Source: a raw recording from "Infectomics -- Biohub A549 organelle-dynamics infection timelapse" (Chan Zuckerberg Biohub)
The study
Live A549 human lung adenocarcinoma cells carrying fluorescent reporters are imaged in 3D over time on Mantis, a combined label-free and light-sheet microscope, to follow organelles during flavivirus infection. With this marker the archive holds 45 dengue fields (five wells) and 9 uninfected control fields (one well).

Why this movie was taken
It is one field of that collection, not chosen for what it shows, so it may be uneventful. Dengue virus was added at MOI 5. Left panel: fluorescence, green = SEC61B (endoplasmic reticulum), magenta = pAL40 (viral infection reporter). From general knowledge, not the record, such sensors are anchored in the endoplasmic reticulum and move into the nucleus once cut by the viral protease. Right panel: label-free phase of the same field, one plane. 67 frames, 30 min apart, from 3 h to 36 h after infection (taking the archive's 'hours post perturbation' as the first frame); 0.227 µm per pixel. Fluorescence is a projection that may not span the whole cell depth, shown with gamma 0.7 and fixed contrast; the brightest parts can saturate. Bleaching, drift and focus are uncorrected. Fields of one well may overlap.

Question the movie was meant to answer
How do the endoplasmic reticulum marker, the infection reporter and the cells' shape behave over time after exposure to dengue virus, and does this differ between cells?

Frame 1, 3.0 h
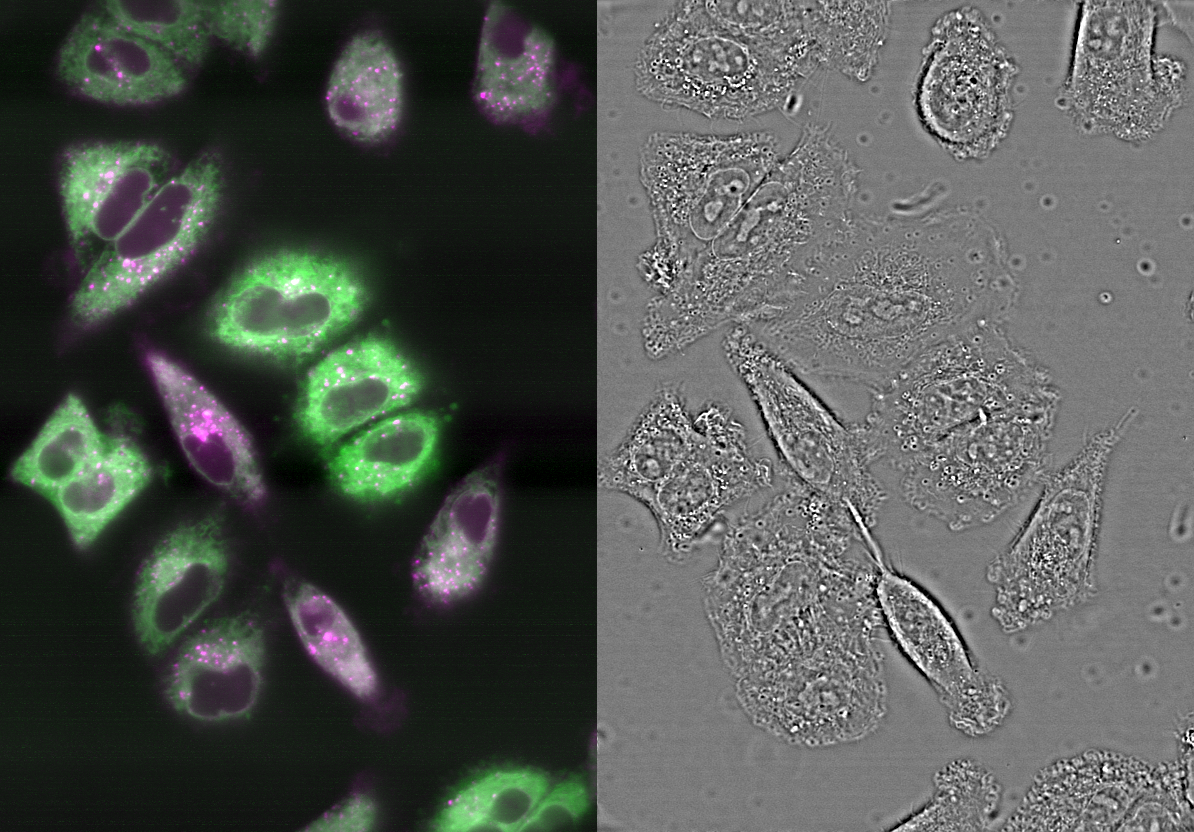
These A549 lung epithelial cells carry SEC61B, part of the ER's protein-import channel, as a marker of the organelle that dengue takes over. In other work, the virus enters by endocytosis, its RNA is translated at the ER into one polyprotein, and replication compartments form from ER membrane. The viral protease NS2B3 helps cut that polyprotein; pAL40 probably senses the same activity, leaving the ER for the nucleus once cleaved. The experiment asks when each cell crosses that threshold, and what then happens to its ER and shape.

At 3 h the cells look like a healthy, sparse, adherent culture. SEC61B fills the cytoplasm as a fine network and outlines smooth nuclear envelopes, and phase shows mostly spread cells with clear nucleoli, alongside a few narrow, spindle-shaped ones. pAL40 sits mainly in the cytoplasm, partly in bright puncta, perhaps lysosomes or reporter aggregates. Nuclei carry only a dim pAL40 signal, which may be baseline leakage or out-of-focus light, so no cell shows convincing protease activity yet, as expected this early.

Cells already differ: the central group is rich in SEC61B, while the spindle-shaped cells have proportionally more pAL40. This probably reflects unequal transgene expression, so each cell is best compared with its own start.

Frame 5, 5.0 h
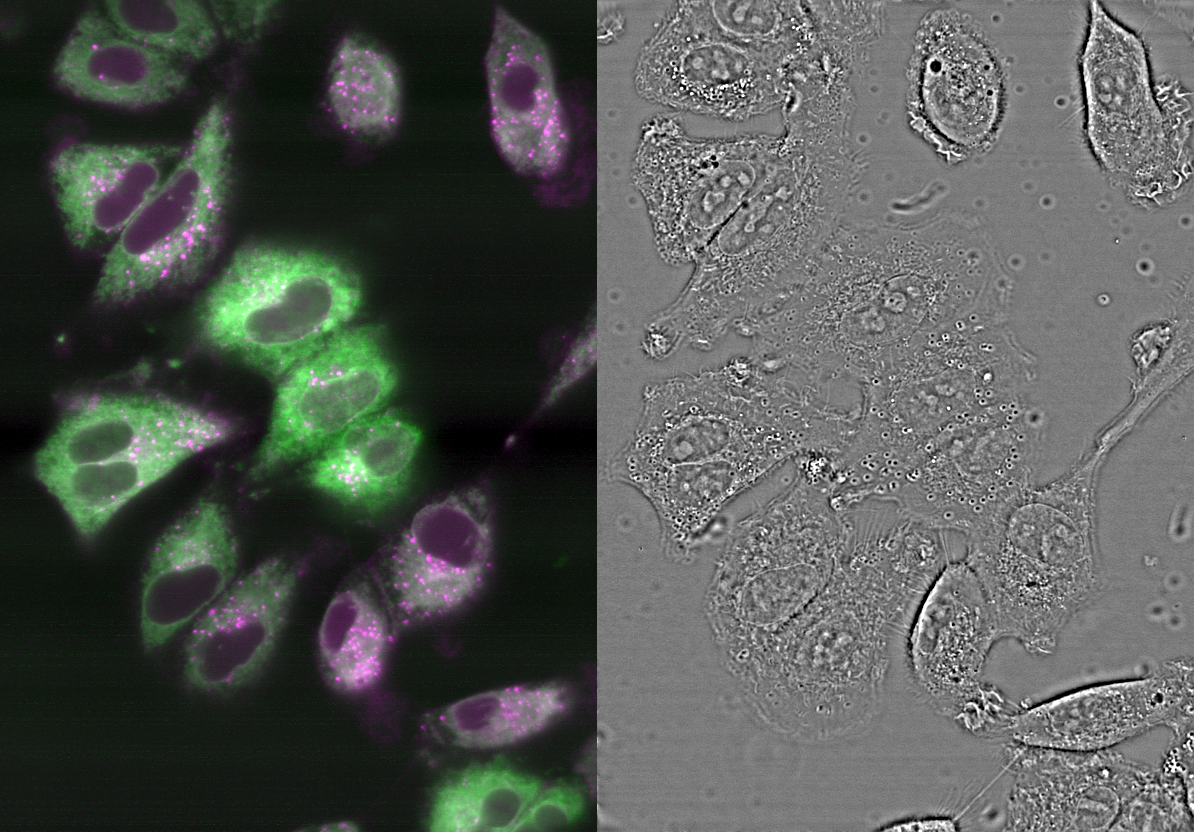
The culture is still in its pre-detection phase. Nuclei in every cell keep only the dim pAL40 signal they began with, so no cell yet shows reporter release, and SEC61B still forms a continuous network with smooth nuclear envelopes. If infection is under way, it has not visibly altered the ER.

What changes is motility. The two spindle-shaped cells move apart while a thin strand still joins them, most clearly at 3.5–4.0 h; it is gone by 5 h. They may be recently divided sisters, or cells pulling out an adhesive tether. The upper one travels several nuclear lengths, nucleus at the rear and ruffles in front. Its clustered pAL40 puncta spread out ahead of the nucleus, as lysosomes or endosomes would around a forward-placed centrosome. Its SEC61B-rich neighbours mostly stay put, though the binucleate-looking cell or pair extends a puncta-filled protrusion.

Faint pAL40 also fills ruffles and the strand, where SEC61B is barely detectable, so some reporter probably lies outside the ER even before cleavage.

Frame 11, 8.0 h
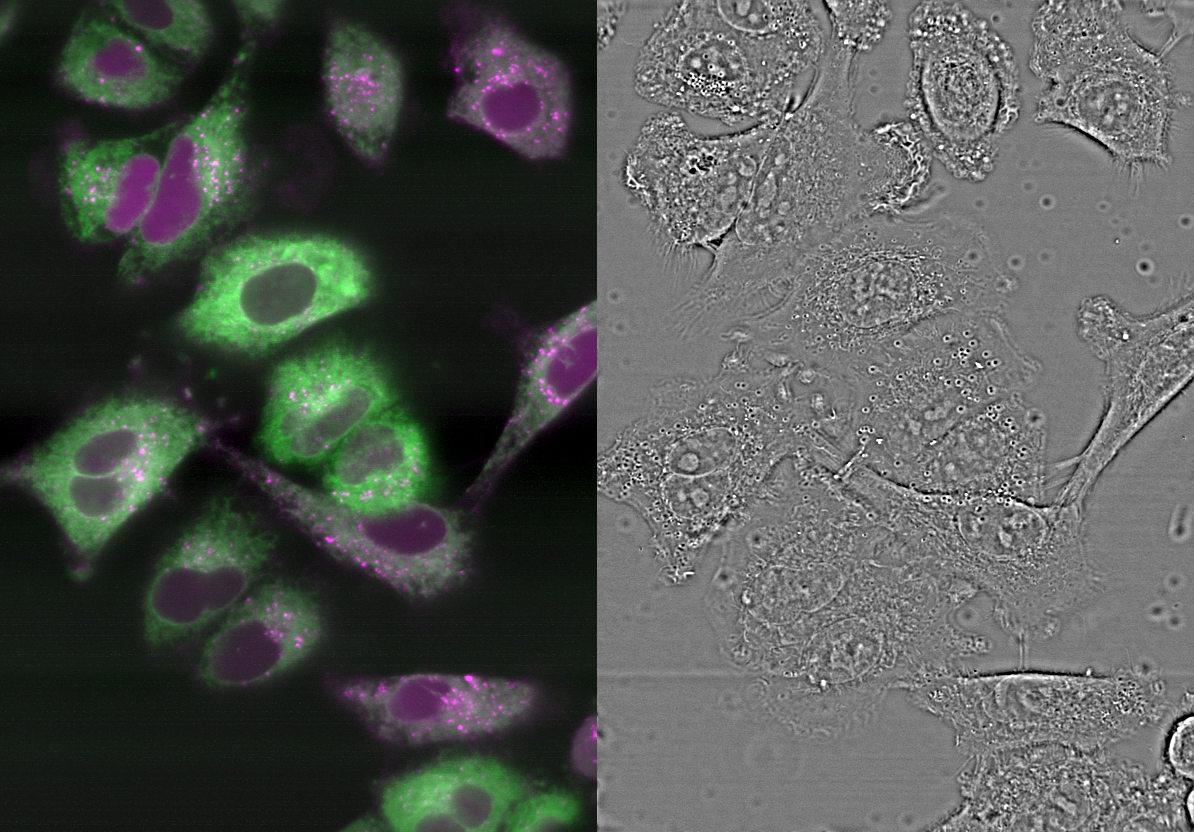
The first cells have probably crossed the threshold of viral protease activity. In the adjoining pair near the upper left, pAL40 builds up in both nuclei from about 6 h until, by 8 h, they clearly outshine most others. Their cytoplasm looks poorer in diffuse pAL40, so relocation of cleaved reporter fits better than rising expression. The cell above them shows a weaker nuclear rise, while the SEC61B-rich group and the binucleate-looking cell stay dim. The pair's near-synchrony could mean they are sisters that inherited one infection, or neighbours that received similar doses; the frames cannot decide.

SEC61B still fills the pair's cytoplasm around smooth nuclei, and both cells remain spread. If this is protease activity, it precedes any ER remodelling visible at this resolution.

Elsewhere motility continues without reporter release: a pAL40-rich cell moves up against the SEC61B-rich group and, from 7 h, extends a long process toward the binucleate-looking cell.

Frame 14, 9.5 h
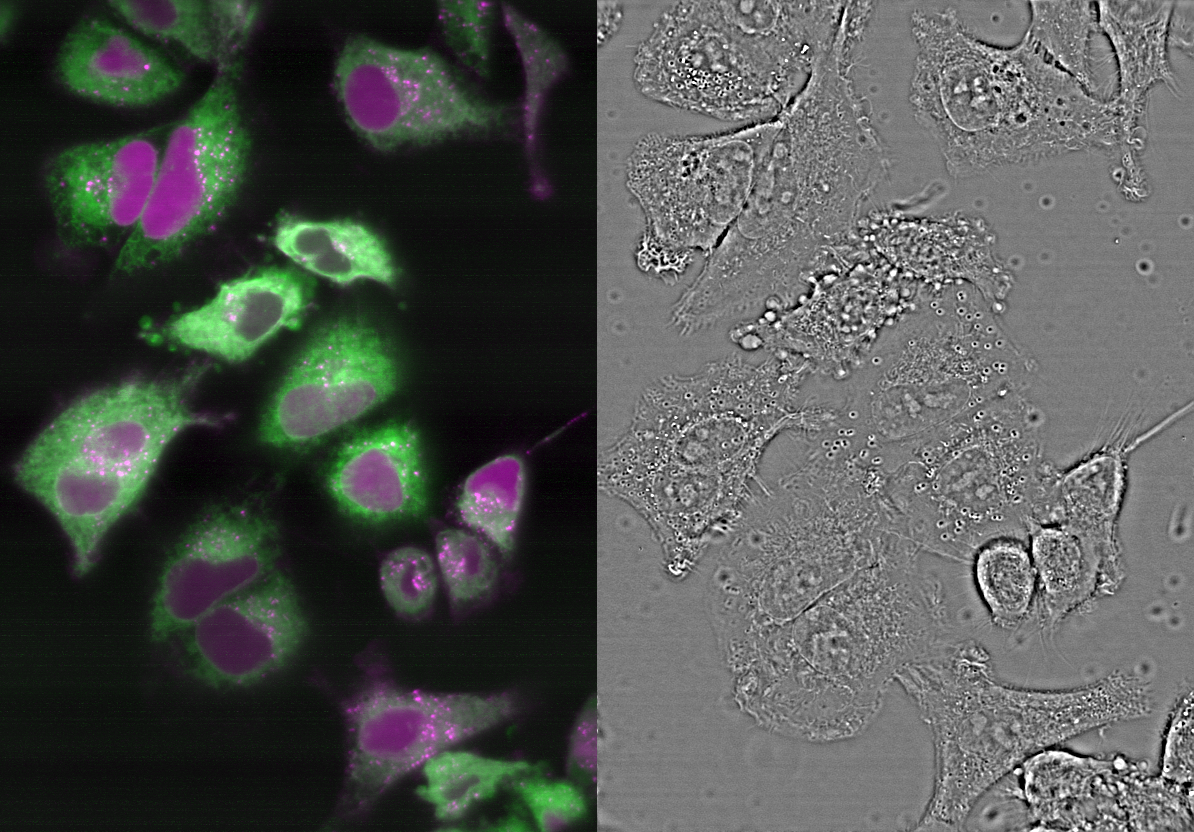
Cell division dominates this interval, so the cell rounding here reflects mitosis rather than viral damage. In the SEC61B-rich cell below the reporter-positive pair, the smooth nuclear outline is lost at 8.5 h and ER pushes into the former nuclear area. By 9.0 h the cell has rounded, its ER packed in bright layers around an SEC61B-poor core, probably the chromosomes and spindle. By 9.5 h two blebbing daughters have re-formed ER-bounded nuclei. These nuclei are dim in pAL40, suggesting that most reporter stayed membrane-anchored despite nuclear envelope breakdown.

The long-process cell also rounds and yields two compact cells, and an SEC61B-rich cell at the lower edge probably divides. The right-hand spindle cell divides into two bodies joined by a thin bridge at 9.0 h; this makes the sister explanation for the 5 h strand more plausible. Its visible daughter enters with a nucleus already filled with pAL40 at 9.5 h, so released reporter was probably passed on.

Nuclear pAL40 keeps rising in the early pair and rises in the lower cell of the SEC61B-rich group, which did not divide, so protease activity is probably appearing there. The rise in the upper-right cell is less certain, because it was also flattening.

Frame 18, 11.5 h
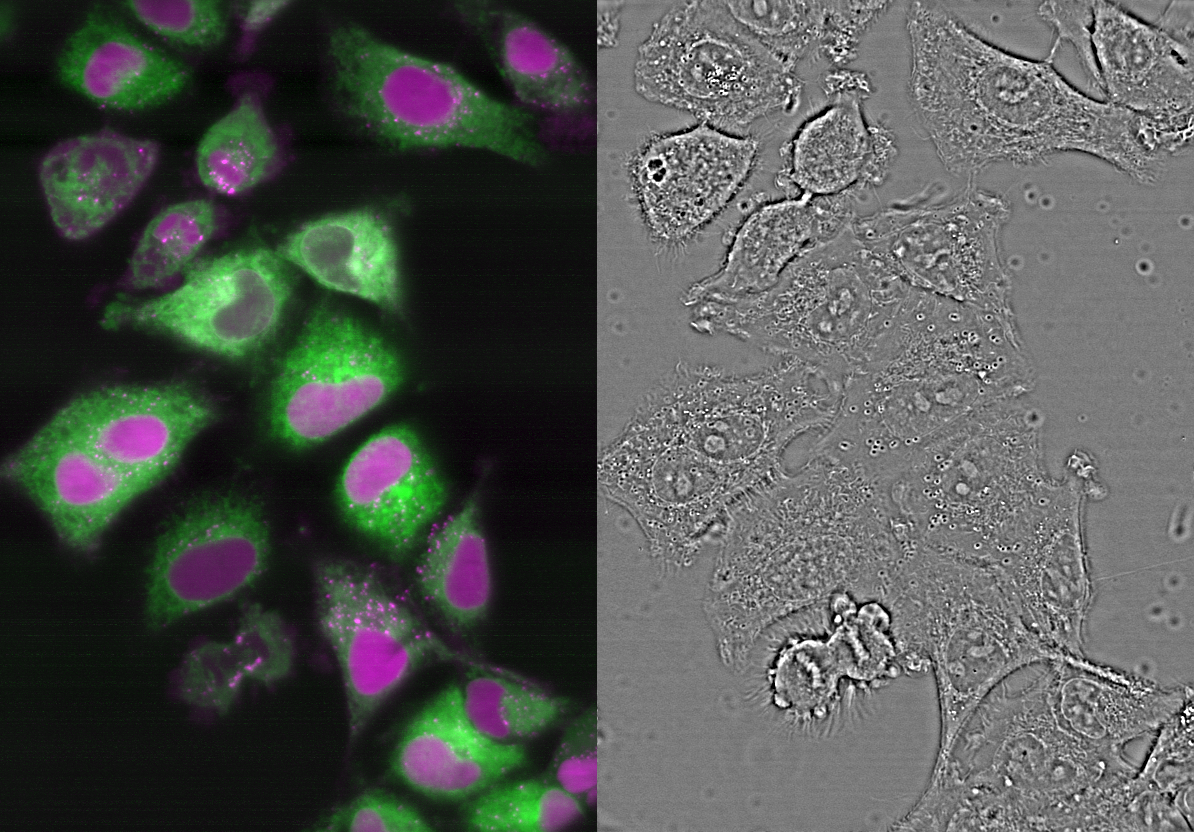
Viral protease activity is probably spreading to more cells, and it does not stop the first reporter-positive cells from dividing. The binucleate-looking cell makes the clearest switch: both nuclei have been brightening since about 8.5–9 h, pAL40 there overtakes the cytoplasm at about 10 h, and by 11.5 h it is roughly twice as bright while the cytoplasm loses diffuse reporter, as expected if cleavage frees it for nuclear import. Both lower cells of the SEC61B-rich group also brighten in the nucleus, but the two daughters born there at 9.5 h stay dim, so timing differs even between neighbours.

In the early-positive pair, the right cell enters mitosis by 11 h and has two daughters by 11.5 h, as its partner follows. Their nuclear pAL40 spreads through the cell when the nuclear envelope breaks down, then begins gathering around the daughters' nuclei. The lost nuclear signal is therefore not reversed infection, and the similar cell-cycle timing favours sisters.

Farther down, another cell rounds and blebs into an hourglass with retraction fibres, probably cytokinesis. Interphase ER remains continuous.

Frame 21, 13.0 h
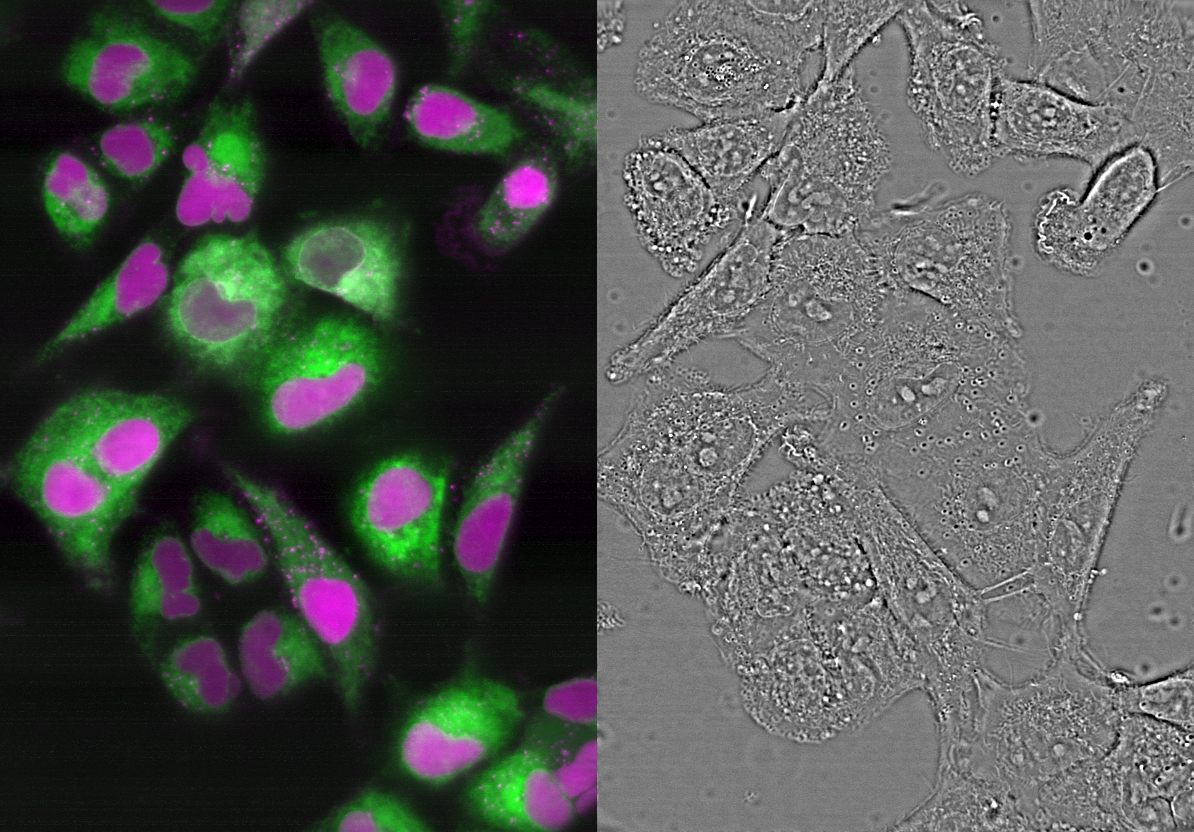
Infected-looking cells keep dividing, and their daughters re-import the reporter quickly, so the released pAL40 pool is probably passed on at mitosis. The second cell of the early-positive pair divides by 12 h, and all four daughters of the pair now have pAL40-filled nuclei. Two more positive cells, at the upper right and above the hourglass, also divide by 12.5 h; their reporter disperses, then refills the daughters' nuclei by 13 h. The hourglass has become two reporter-positive daughters, confirming cytokinesis.

Mitosis alone does not explain this loading, because the SEC61B-rich daughters born at 9.5 h still have dim nuclei ringed by ER. They are either uninfected or below the protease threshold, although the left one's nucleus is slightly brighter than just after its birth.

Several new nuclei are notched, and one of the pair's daughters has a strongly lobed nucleus with its ER bunched beside it. Uneven envelope reassembly or faulty chromosome segregation could cause this; a viral role is unproven. At the far right, a positive cell compacts but keeps a ruffled front, suggesting retraction or movement rather than death. Interphase ER still shows no clear remodelling.

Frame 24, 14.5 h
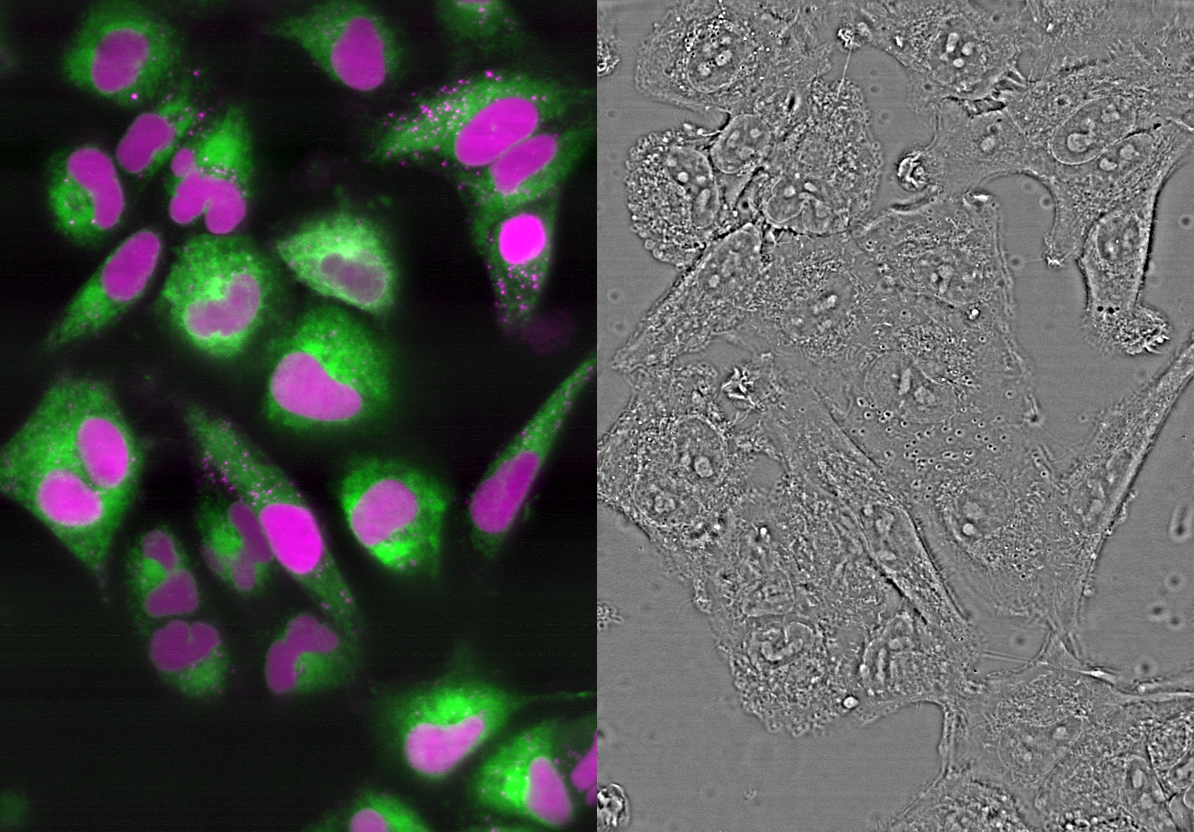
The last clear holdouts are probably starting to switch. In the left SEC61B-rich daughter born at 9.5 h, nuclear pAL40 rises steadily while its cytoplasm loses diffuse reporter, as expected from cleavage and import. Its sister lags: its nucleus brightens only slightly, partly perhaps because it is shrinking and folding, and its cytoplasm keeps the reporter. Even sisters therefore differ in timing, perhaps through unequal inheritance of viral RNA or local differences in replication.

The ER may now be reorganising. In the left daughter, dense SEC61B collects in a deepening nuclear notch; the undivided cell below has a similar ER mass against its indented nucleus, so faulty mitotic reassembly cannot explain every case. In other work, flavivirus replication membranes gather beside the nucleus, but a normal centrosome–Golgi region can also indent it. Lobed nuclei among recently divided cells persist.

The compacted right-hand cell elongates behind its ruffled front, supporting migration rather than death. No new division is evident.

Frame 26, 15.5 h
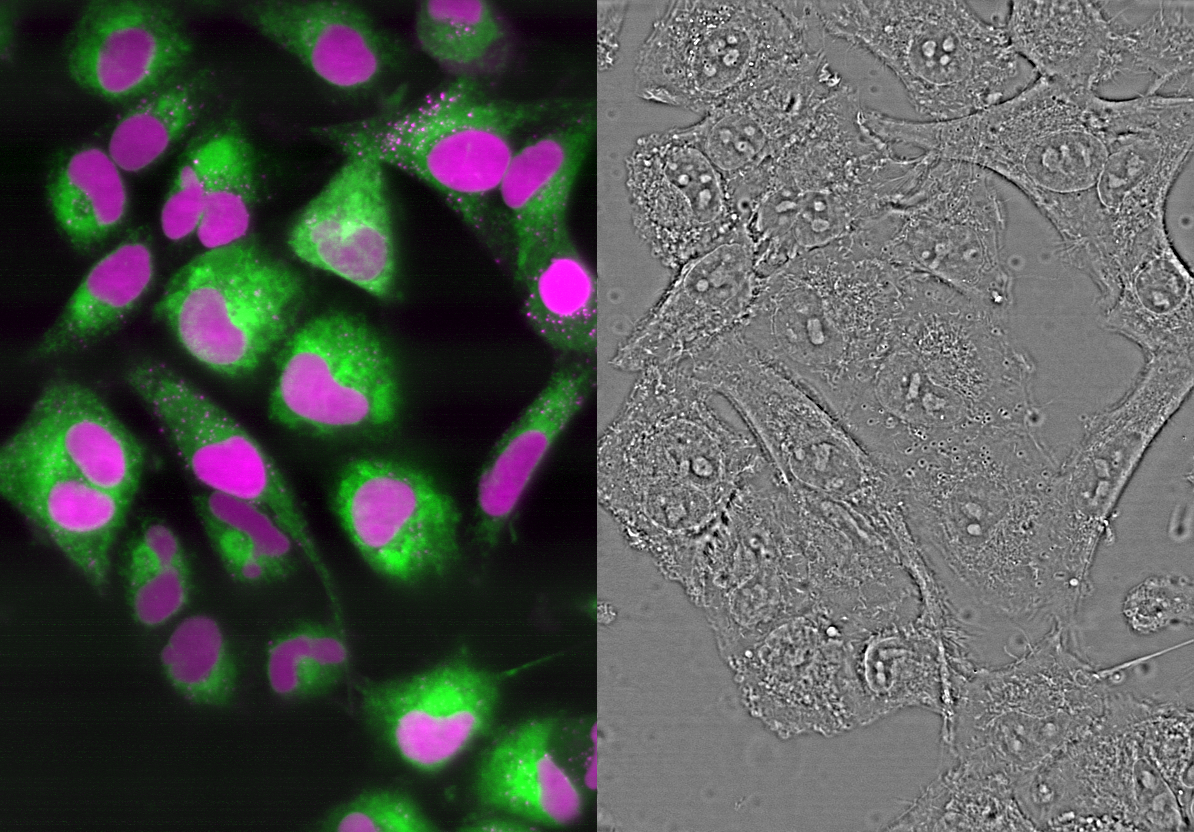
Infected-looking cells are reshaping their nuclei reversibly while most stay spread and several crawl. In the left SEC61B-rich daughter, the nuclear notch shallows to a smooth bean shape and the dense ER beside it spreads out, as its cytoplasm loses still more diffuse pAL40, supporting continued cleavage and import. Its sister still holds reporter in the cytoplasm, yet SEC61B now concentrates in a sharper notch in its nucleus. Indentation therefore does not track reporter release; shifting pressure from a centrosome–Golgi region or the cytoskeleton is probably involved, which weakens the earlier suggestion of viral ER remodelling.

Among the lower cells, one deeply notched nucleus also becomes a smooth oval while its neighbour's stays bent, so some lobing is deformation rather than permanent mitotic damage.

The reporter-positive spindle cell carries its nucleus forward behind a broadening front and leaves a thinning tail. The bright-nucleus cell at the right also advances, so protease activity has not yet stopped motility. No clear division or death occurs.

